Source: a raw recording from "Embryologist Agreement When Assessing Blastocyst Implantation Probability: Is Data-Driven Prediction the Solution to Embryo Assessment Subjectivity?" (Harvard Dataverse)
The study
The deposit holds 143 time-lapse recordings, each of one human IVF embryo. Its spreadsheets show that embryologists and a model graded the videos for implantation probability, and that three embryologists also gave morphology scores. There are no treatment or control groups.

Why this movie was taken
It is one recording of the collection, not chosen for what it shows, so it may be uneventful. A living embryo sits in a round microwell of a time-lapse incubator (EmbryoScope-type, inferred); the large ring is the well wall. Grey is label-free transmitted light at one focal plane, so out-of-focus parts are blurred or missed. 480 frames, about 15 min apart, run from 0.5 h to 120.2 h on the instrument's clock (zero inferred as insemination); frame 100 = 25.2 h, 200 = 50.1 h, 300 = 75.3 h, 400 = 100.3 h. Pixel size, insemination method and culture conditions are unknown; no stimulus or treatment is recorded. The 664 source frames were resampled to even steps, so a frame may repeat; a later stretch without the embryo was cut. Corner labels are blanked and there is no registration. Abrupt whole-field shifts in position, focus or brightness are probably instrumental.

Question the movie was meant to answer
How do this embryo's appearance and organisation change over the recording, if at all, and when?

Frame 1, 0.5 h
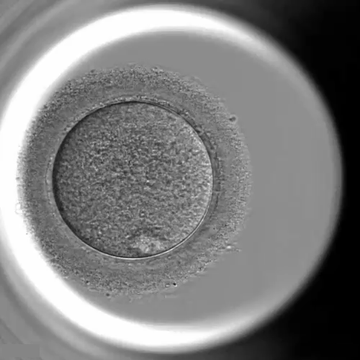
This is a single human egg at the very start of development, still one cell, and its next five days depend first on stores the mother loaded into it. The egg's plasma membrane encloses a finely granular cytoplasm packed with mitochondria, membranes and maternal RNA and protein. Around it lies the zona pellucida, a thick glycoprotein coat with a rough outer surface, which binds sperm and later holds the blastomeres together. Almost no cumulus cells remain on it; such early stripping suggests sperm injection, though the method is not recorded.

In human eggs generally, sperm-triggered calcium waves complete meiosis II and release a second polar body. Two pronuclei then form, and cleavage without growth follows from roughly one day. The embryo's own genome takes over mainly around the four- to eight-cell stage, before compaction and blastocyst formation. The recording asks which of these steps this embryo reaches, and when.

At 0.5 h the cell is round and undivided, nearly filling its zona with only a narrow perivitelline space. No pronuclei are visible, as expected this early, and no polar body is clear in this plane. A paler patch beneath the cortex has fewer coarse granules; it may be an organelle-poor zone near the meiotic spindle, but the spindle itself cannot be seen.

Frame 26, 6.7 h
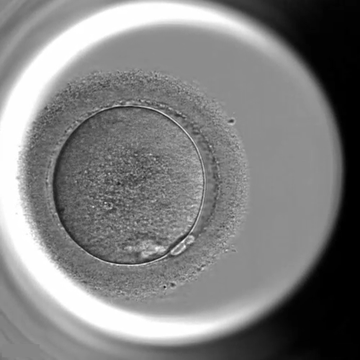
The egg has probably completed meiosis II and released its second polar body, which means it has activated. At about 3.5 h a thin, flattened body appears at the cell surface next to the pale patch; it thickens by 4.7 h, and by 6.7 h two small bodies lie side by side in the perivitelline space. The smaller could be the first polar body or a fragment; the plane does not settle which.

The site fits the earlier guess of a nearby spindle, but the patch persists after extrusion, so it cannot be the spindle zone alone. It may be a local organelle cluster, or polar-body material seen through the egg.

The egg narrows slightly and draws away from the zona on one side, as activated eggs often do through cortical contraction and fluid release. By 6.7 h coarse granules concentrate centrally, leaving a smoother periphery. In other zygotes, sperm-aster microtubules draw organelles inward, probably here too. No pronucleus is clear yet.

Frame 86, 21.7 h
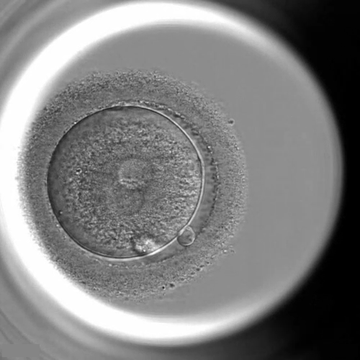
The egg has become a zygote with at least one clear pronucleus and probably two, which would indicate normal fertilization. A pale disc emerges off-centre, toward the polar-body side, by about 10.2 h, drifts inward, and is distinct by 16.7 h and larger by 21.7 h, as a nuclear envelope forms around decondensing chromatin and imports protein. In other zygotes microtubules and dynein bring pronuclei together and to the centre, probably here too. A fainter round outline lies against the disc from about 18.2 h, probably the second pronucleus, slightly out of focus. The small nucleolar precursor bodies, scattered at 16.7 h, line up by 21.7 h on the side facing that outline. In other human zygotes, chromatin gathers with them at this interface before the parental genomes unite; DNA replication occurs in this period but cannot be seen here.

Coarse granules move from the centre into a ring, leaving smoother cytoplasm around the pronuclei and beneath the cortex, probably through microtubule transport. The polar body rounds up by about 10 h, and only one profile remains, so the earlier pair is unresolved. The patch stays inside the egg and compacts, favouring an organelle cluster or refractile inclusion.

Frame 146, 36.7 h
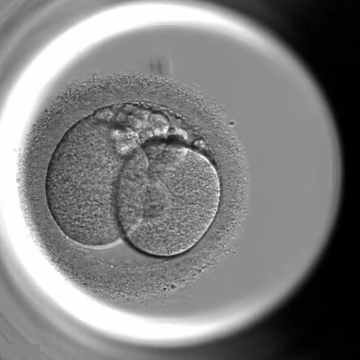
The zygote has entered mitosis and completed its first cleavage, but part of its cytoplasm has been pinched off as fragments. By 23.7 h the pronuclear outlines are gone and the granule ring and smooth cortex are merging into even cytoplasm, indicating pronuclear envelope breakdown, after which a spindle would assemble. Between 26.0 and 26.2 h a furrow separates two similar-sized blastomeres, consistent with actomyosin ring constriction. Membrane-bound fragments, absent at 26.0 h, crowd one end of the cleft; they probably arise from unstable cortical blebbing around division. Their DNA content cannot be judged.

The blastomeres change shape strongly for about two hours, then round up and overlap, while the fragments persist without obvious reabsorption. Both cells remain undivided through 36.7 h; interphase and DNA replication probably fill much of this time. A pale round patch in one blastomere, clearest near 30-31 h, is probably its nucleus. Darker rounded profiles in or over the other from about 32 h could be nuclei, but overlapping fragments are as likely.

The polar body can be followed to about 26.5 h at the end of the cleft opposite the fragments, then is lost. A bright patch near the fragments may be the earlier inclusion, moved by cell rotation, or overlapping fragment material.

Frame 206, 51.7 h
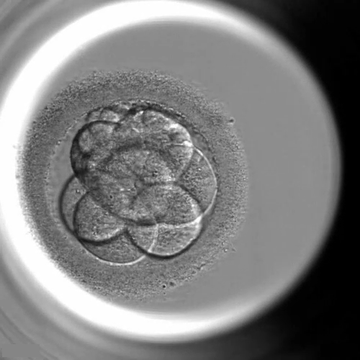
The embryo has completed two further rounds of cleavage, moving from two cells to about eight, though overlap prevents an exact count. Both blastomeres divide within about half an hour, near 37.5-37.7 h, giving probably four cells that then become irregular and closely pressed by 39 h. They round up by 41.7 h and hold their number through 49.2 h.

In this pause, a smooth, round body lies by the cleft between two lower blastomeres. It appears at a cell edge by 39.2 h, shifts over one cell, and is still there at 49.7 h, squeezed against the neighbour that has just divided and within a cell about to cleave or beside it. A nucleus would have dispersed by then, so it is more likely a fragment or the displaced polar body caught between cells.

Most or all of the cells then divide between 49.5 and about 51.0 h, the lower ones first, so their cycles are fairly synchronous. The daughters are smaller because cleavage partitions the egg's cytoplasm without growth. The embryo's genome is usually becoming active at this stage, but that cannot be seen here.

The blastomeres keep distinct, rounded outlines, so compaction has not begun. Fragments persist beneath the zona at the original end; fewer are visible, but cells may hide or have reabsorbed some.

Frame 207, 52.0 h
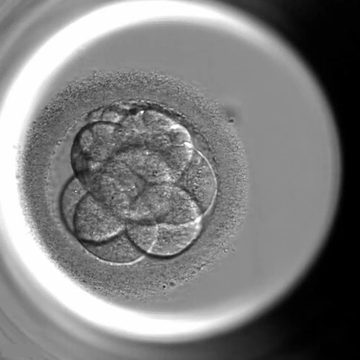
The embryo is probably settling after its third round of cleavage, with the cells at its centre adjusting their contacts rather than starting a new division. The central mass already showed partitions by about 51.0 h. At 51.7 h they are faint; fifteen minutes later a curved boundary again runs clearly through it, marking off a rounded cell from the neighbour above. This fits daughters rounding apart or sliding slightly through the focal plane. The outer blastomeres keep their outlines and positions, so a whole-field focus change is unlikely.

Small rounded outlines also sharpen in the upper blastomere group near the fragments. They may be surface blebs, common around cytokinesis, or existing fragments uncovered by cell movement. In the blastomere at the side, coarse granules stand out more, perhaps as organelles redistribute after mitosis.

The count remains about eight, and the cells are still individually rounded, with no sign of compaction.

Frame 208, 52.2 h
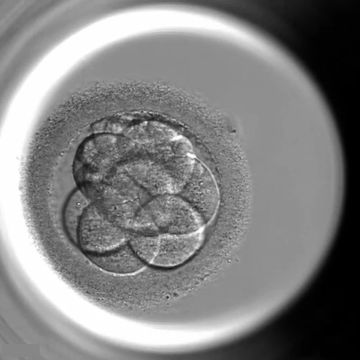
The embryo is settling after its third round of cleavage, and the whole well and embryo shift together, so that displacement is not cell movement. The clearest real change is in the central blastomere above the lower pair. Its upper edge, blurred and notched 15 minutes ago, now forms a more continuous arc, and its outline can be followed through the overlap with its neighbour. This fits a new daughter rounding as cortical actomyosin tension evens out after division, although a slight focus change could also sharpen it.

A thin, kinked, refractile line crosses the neighbouring central cell. A similar line has come and gone there since about 50.5 h, when these cells were dividing, so it is probably a membrane fold or narrow cleft between overlapping cells rather than a new furrow. Several of the small rounded outlines in the upper group have become less distinct, which weakly favours transient blebs over stable fragments, but focus could explain this too. The count stays near eight, and compaction has not begun.

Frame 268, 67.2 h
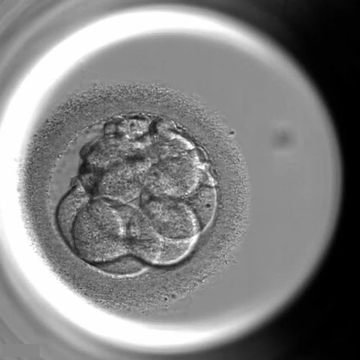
The embryo first holds at about eight cells through a long, probably interphase pause, then its upper and central blastomeres reorganize, perhaps as a fourth cleavage round begins unevenly. Arrangement changes little to 57.2 h. Between 59.7 and 64.7 h the large central cell withdraws from over the lower pair, and smaller rounded profiles become distinct; a narrow central gap opens between them by about 66.7 h. Division of one or two cells would explain this, but no furrow can be followed, so cells sliding past each other remains possible.

Small blebs appear on both sides of the upper group at about 62 h, and by 67.2 h its margin is crowded with small bodies. Unstable actomyosin cortex around mitosis probably pinches off more cytoplasm. This persistence and spread weaken my reading at 52.2 h of merely transient blebs.

The lower blastomeres keep smooth outlines, and boundaries remain sharp: contacts have not flattened into a compacted mass.

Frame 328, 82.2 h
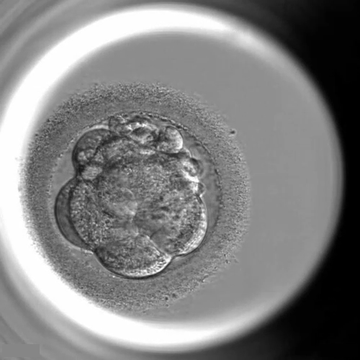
The embryo first loosens and then compacts: separate blastomeres join into a cohesive early morula, most abruptly between 74.7 and 79.7 h. At 67.5-68.7 h the lower cells swing outward and round up, a lower cell resolves into two profiles, and the central gap widens, probably through mitotic rounding and division or through cells sliding apart. By 72 h the gap begins to narrow, and by 74.7 h the central cell has straight, angular contacts. At 75.0-75.2 h a flank cell gives way to two overlapping profiles, a likely division, and the outer cells stay irregular through 77.2 h. By 79.7 h most internal boundaries have faded into a continuous mass.

In human embryos generally, actomyosin tension at free surfaces drives compaction while E-cadherin holds contacts together; the same probably happens here, but neither is visible.

Compaction is incomplete at 82.2 h: the lower cell still bulges and keeps a sharp internal border. Fragments stay outside the mass, beneath the zona, probably because they cannot join its contractile, adhesive network. Two smooth bodies also protrude along one side; they may be excluded cells, large fragments or out-of-focus blastomeres. Lost boundaries make the cell number uncertain.

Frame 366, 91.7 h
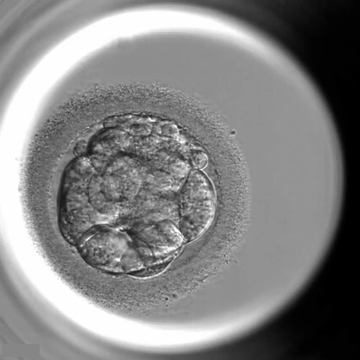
The morula first tightens, then partly loosens again, probably as its cells enter another asynchronous round of division. From 82.2 to 85.5 h its outer contour becomes smoother, although thin internal borders remain, and the two protruding side bodies are drawn toward that contour. This favours out-of-focus blastomeres over excluded fragments.

At 86.7-87.0 h one flank cell bulges out behind a deep cleft; by 88.7 h two overlapping profiles occupy its place, which fits a division. Straight, angular borders spread through the mass by 88.5 h, and by 90.2 h it holds many smaller profiles. Mitotic cells stiffen their cortex and round up, weakening neighbour contacts, which would explain this; no furrow can be followed, so cell rearrangement or a pause in compaction remains possible.

By 91.7 h a wedge-shaped cell flattens against the mass, two lower cells are sharply outlined, and a rounded profile lies centrally, perhaps an inner or overlying cell. Compaction is therefore reversible and still incomplete. Fragments stay beneath the zona, outside the mass. Pale areas near the lower cells are too ambiguous to call a blastocoel.

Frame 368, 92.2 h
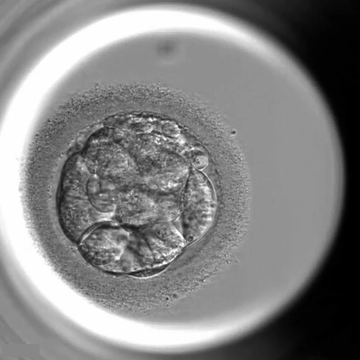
A cell in the middle of the morula has probably just divided, which supports the asynchronous cleavage round I suggested earlier. The rounded central profile, which I had called an inner or overlying cell, now looks more like a cell in mitosis. It is nearly circular at 91.7 h and broader at 92.0 h, extending toward the lower cells. By 92.2 h that circle is gone, and a dark cleft separates two granular masses, one above and one below. Rounding, then elongation, then cleavage within about half an hour fits a spindle separating chromosomes and an actomyosin ring constricting between them. Neither is visible, and neighbours sliding over one another could produce a similar cleft.

A curved border beside the cleft persists and now encloses small compartments, perhaps overlapping cell edges or fragments. The lower cell nearest the wedge-shaped cell loses some of its sharp upper outline, while the wedge itself stays flattened. Compaction remains incomplete, and no blastocoel is evident.

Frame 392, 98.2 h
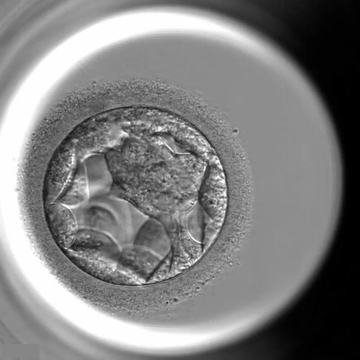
The embryo has begun cavitating and is now an early blastocyst, with fluid accumulating between its cells. By 93.2 h angular, clear pockets open among the lower cells and along one flank, and by 94.2 h another is distinct beside the wedge-shaped cell. The first two enlarge and largely join between 95.2 and 97.2 h, while the wedge-side pocket still looks separate at 98.2 h.

In mouse embryos, Na⁺/K⁺-ATPase draws water through sealed outer cells, and pressure splits contacts into small lumens that coalesce; these scattered pockets fit that process. The curved lines crossing the cavity are probably remaining cell bridges or cells in other planes.

Pressure swells the embryo until the perivitelline space closes by about 96.2 h, pressing fragments against the zona. Peripheral cells flatten, probably as trophectoderm, while the cohesive granular mass probably includes future inner cell mass. The ambiguous pale areas at 91.7 h may have been the first pockets.

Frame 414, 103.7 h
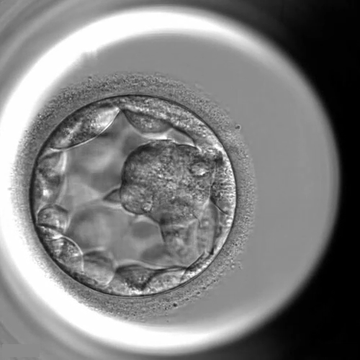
The embryo has become an expanding blastocyst: its outer cells keep moving fluid inward faster than it leaks out. The space inside the zona widens steadily by about 12-13% with no collapse, and the zona thins as it stretches, so the epithelium is probably well sealed by tight junctions. Most partitions between the pockets disappear by about 101 h, leaving one dominant cavity, which supports the coalescence I proposed earlier.

The granular mass rounds into a cohesive probable inner cell mass by 100 to 101 h, then becomes more lobed. At 102.7-103.2 h a rounded, cell-sized lobe bulges from its cavity side, and by 103.5 h it is drawn back, perhaps a cell rounding in mitosis or a large bleb. A broad cell bridge still ties the mass to the lower wall, separating the wedge-side pocket in this plane. Between 102 and 103.7 h, fluid also opens a gap above it, leaving its broadest attachment along the side wall. A pointed projection into the cavity at 103.7 h may be a stretched cell contact.

Trophectoderm cells spread around the wall, but many still bulge inward, so they are not yet a thin sheet. Fragments are no longer distinguishable beneath the zona.

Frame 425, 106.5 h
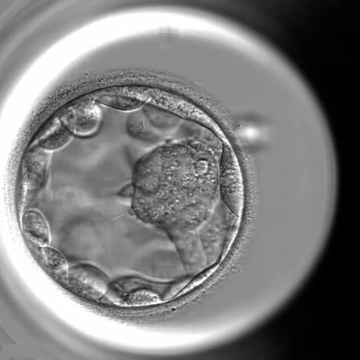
The blastocyst expands about twice as fast as before while its inner cell mass tightens and its trophectoderm probably adds cells. The space inside the zona widens steadily by about 11%, roughly a third more volume if spherical, with no collapse; the zona thins further, so fluid pumping still outpaces leakage.

A large outer cell bulges and rounds from 104.7 to 105.7 h, and by 106.0 h two rounded profiles with a cleft between them occupy its place. Both persist at 106.5 h, which fits mitotic rounding and cytokinesis in the plane of the wall, although two overlapping cells pulling apart is possible.

The lobed inner cell mass becomes a compact, nearly round ball, probably through cell adhesion and surface tension. Its lower bridge narrows, and its border with the side wall sharpens. The pointed projection shortens by 106.5 h, supporting my reading of a stretched cell contact, now perhaps giving way. From 105.5 h a separate fine thread, attached lower on the mass, is visible in the cavity, possibly another stretched contact.

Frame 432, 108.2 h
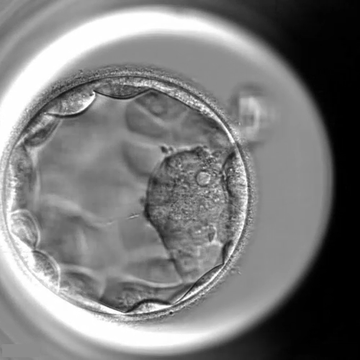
The blastocyst keeps expanding at about the same rate, and the pressure is probably reshaping both of its cell populations. The space inside the zona widens by another 7% without collapse while the zona thins, so fluid transport still outpaces leakage across the trophectoderm.

Many wall cells spread as their share of the surface grows. The rounded cell of the presumed dividing pair flattens into a low dome by 108.2 h, as daughters re-adhere after mitosis, which supports that reading. Along the lower wall, a domed profile breaks into smaller ones by 106.7 h, and a thin stretched profile lies there by 107.5 h; division, spreading or cells shifting through the plane could each contribute.

The inner cell mass changes from a ball into an elongated wedge against the side wall, merging with its lower bridge, probably because spreading attachments pull on it. Its pointed projection is largely gone by 107.5 h, as expected if that stretched contact released. The separate thread lower on the mass persists and can be followed farther across the cavity, so it is probably a taut cell tether, still intact.

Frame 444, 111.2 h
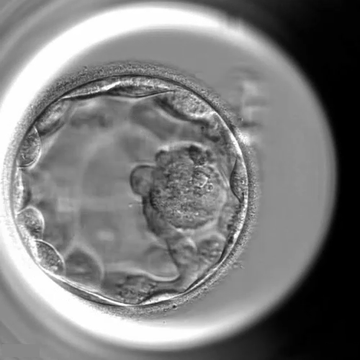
The blastocyst's expansion falters: it twice shrinks abruptly, so its epithelium is probably beginning to leak. Its radius drops by about 4% between 108.2 and 108.5 h, recovers within an hour, slowly reaches a maximum at 110-111 h, then drops by about 5% between 111.0 and 111.2 h as the zona looks thicker. Cavity fluid probably escapes through trophectoderm junctions, or the cells contract; a slight shift of the dish at both moments leaves a handling effect possible. The cavity stays open, so neither is a full collapse. Several wall cells bulge inward as stretch relaxes; mitotic rounding could contribute.

The inner cell mass draws back from the side-wall cells from about 109.2 h, and by 110.7 h its lower border separates it from the rounded bridge cells. The wedge at 108.2 h was therefore transient, and cohesion probably now outweighs pulling. Each shrinkage comes with a bulge on its cavity side, small from 108.5 h and large and smooth at 111.2 h, probably blebs. The tether is only intermittently visible, so whether it is intact is uncertain.

A dark granular cluster forms at the top of the mass at about 108.5-109.5 h beside a round, vacuole-like body; dying-cell material is possible.

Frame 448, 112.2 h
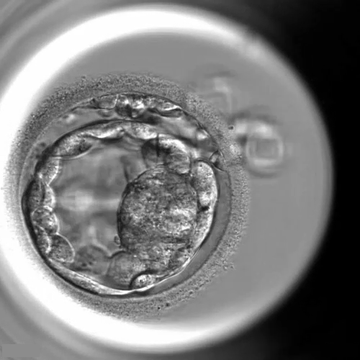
The blastocyst abruptly collapses: its trophectoderm loses fluid faster than it can pump it in, probably through a junctional leak with actomyosin contraction helping, though no rupture is visible. Its size still holds at 111.5 h, but by 111.7 h the wall away from the lower attachment has pulled off the zona. By 112.0 h that wall is nearly flat, and the zona, no longer stretched, is smaller and thicker. The slight shrinkage by 111.2 h may have been an early leak.

Trophectoderm cells, relieved of stretch, become thicker and rounder, while the inner cell mass stays cohesive and presses against them and the lower cells. Its smooth bulge is gone by 111.5 h, favouring a bleb. Small bodies stay on the zona, briefly joined to the receding wall by a thin strand; they are probably the earlier fragments, hidden rather than lost, though detached cells are possible.

By 112.2 h the flat wall arches outward again while the gap beside the inner cell mass widens, suggesting rounding up more than refilling. A substantial cavity remains.

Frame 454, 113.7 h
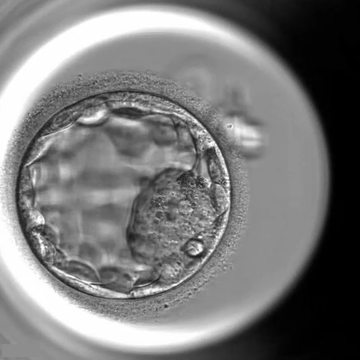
The blastocyst reseals and refills within about an hour, so the collapse was a reversible leak, not the failure of its epithelium. The detached wall moves back toward the zona by 112.5 h, nearly reaches it by 112.7 h and has closed the gap by about 113.0 h; the zona then widens more slowly, by a few percent, as it again resists expansion. Trophectoderm junctions have probably closed and ion pumping again draws in water. My reading at 112.2 h of rounding more than refilling now looks too cautious: refilling had probably begun.

Renewed stretch flattens most wall cells, although a few on the side opposite the inner cell mass still bulge. The inner cell mass stays cohesive and returns with its side wall, while fluid reopens space above it and draws a contact with the upper wall into a curved strand by 113.5 h. A small round body appears beside its lower edge at 113.0 h and persists, perhaps an extruded cell, a fragment or a vacuole.

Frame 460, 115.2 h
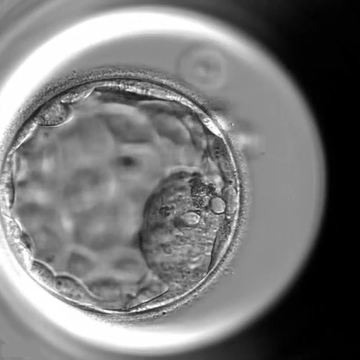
The blastocyst is now expanding strongly, so its epithelium has resealed well enough for fluid pumping to outpace leakage. The space inside the zona widens steadily by about 13%, some 40% more volume if spherical. The zona thins markedly but remains unbroken, with no hatching, and most trophectoderm cells flatten further.

One wall cell opposite the inner cell mass is bulging at 113.7 h, becomes ragged at 114.0 h, rounds at 114.2 h and flattens by 114.5 h. Its neighbour then swells into a granular dome by 115.2 h. Blebbing and re-spreading after mitosis, followed by mitotic rounding next door, could explain this, but no division is resolved.

The inner cell mass stays cohesive, with a smoother cavity face. The small body at its lower edge disappears by 114.0 h, when another sharpens between the mass and side wall; it may have moved, or these may be separate bodies. An oval body over the mass and the dark granular cluster at its top match ones seen before the collapse, so the collapse probably did not create them. They may be extruded or dying cells, or vacuoles.

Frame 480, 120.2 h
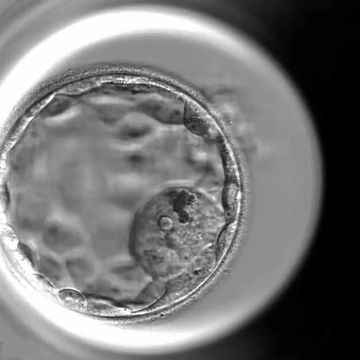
The blastocyst ends the recording expanded but unhatched: its cavity reaches a plateau by about 115.7 h, only a few percent wider than at 115.2 h, the thin zona is unbroken, and no further collapse is seen. Pumping now roughly balances leakage and the resistance of the stretched zona.

The inner cell mass again rounds up. At 116.0-117.0 h its top is drawn to a peak by strands running to the wall; by 118.5 h that peak is blunt, and from 117.7 h a fine thread spans a widening gap to the side wall. By 120.2 h the mass is a smooth ball with a clearer border against the lower cells, so cohesion probably outcompetes its lateral attachments.

The dark cluster condenses and persists, favouring dying-cell debris, common in human blastocysts. The body beside the wall is mobile: it slides down along the mass between 115.7 and 116.2 h and is lost by 116.5 h. The oval body over the mass fades and returns, ending as a sharp round body at 120.2 h that is probably the same one, so a vacuole or enclosed debris is likelier than a passing cell.

The granular wall dome flattens by about 117 h, while cells above the mass and on the lower wall round up by 120.2 h, suggesting continued trophectoderm mitoses, though no division is resolved.

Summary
This embryo turns one large egg into a fluid-filled blastocyst, first by dividing maternal cytoplasm without growth, then by building a pumping epithelium. A probable second polar body appears by 6.7 h. At least one pronucleus, probably two, is seen from about 10.2 h and gone by 23.7 h. Cleavage gives two cells plus fragments by 26.2 h, probably four by 37.7 h and about eight by 51.7 h. After a pause and an abrupt loosening at 67.5-68.7 h, the blastomeres compact, mainly at 74.7-79.7 h, then partly loosen again at 87-92 h, probably while dividing.

Clear pockets open from about 92.7 h and merge into one main cavity by about 101 h. As outer cells probably pump ions and water follows, the zona stretches and thins, while presumed trophectoderm flattens around a cohesive inner cell mass. After brief shrinkages at 108.5 and 111.2 h the blastocyst collapses at 111.7-112.2 h, closes the gap by about 113.0 h, and ends at 120.2 h expanded, close to its 108.2 h size, and unhatched.

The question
The movie answers clearly that the embryo is reorganized, and when its main stages occur: single cell (0.5 h), about eight rounded cells (52.0 h), partly compacted morula (92.2 h) and expanding blastocyst (108.2 h and 120.2 h). The first three cleavage rounds fall at 26.0-26.2, 37.5-37.7 and about 49.5-51.0 h; 74.7-79.7 h show compaction, 92.7-98.2 h cavitation, and 111.5-113.0 h collapse and recovery. It answers only partly at cell level: the second pronucleus, counts beyond eight and most later divisions are unresolved in one focal plane. Cell fate is inferred from position and shape. Genome content, hatching and implantation cannot be judged.

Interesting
1. Compaction partly reverses at 87-92 h, just before cavitation, suggesting that mitotic rounding loosens contacts. The loosening is clear; the cause is moderately likely. Live three-dimensional imaging of DNA, cortical actomyosin and membranes in donated research embryos could test whether loosening cells are mitotic.

2. Two abrupt shrinkages of about 4-5% in radius precede the collapse at 111.7-112.2 h, when the wall away from the lower attachment peels off the zona, then returns within about an hour. A worsening junctional leak could explain this, with contraction or handling contributing. Collapse and recovery are certain; the mechanism is uncertain, as it is for human blastocysts generally, where collapse is linked to lower euploidy and pregnancy rates [PMC10546075]. Fluorescent dextran entry, junction imaging and acute contractility inhibition could separate the causes.

3. A dark cluster at the top of the inner cell mass forms at about 108.5-109.5 h, before the collapse, and is condensed at 120.2 h. It may be dying-cell debris, perhaps from eliminated abnormal cells; cells that fail to join at compaction in other human embryos often carry chromosome losses [PMC5575028], but no such link is shown here. Its persistence is fairly clear; death is a moderate guess, and abnormality speculative. Focal stacks, cleaved-caspase staining and single-cell sequencing could locate and identify it.

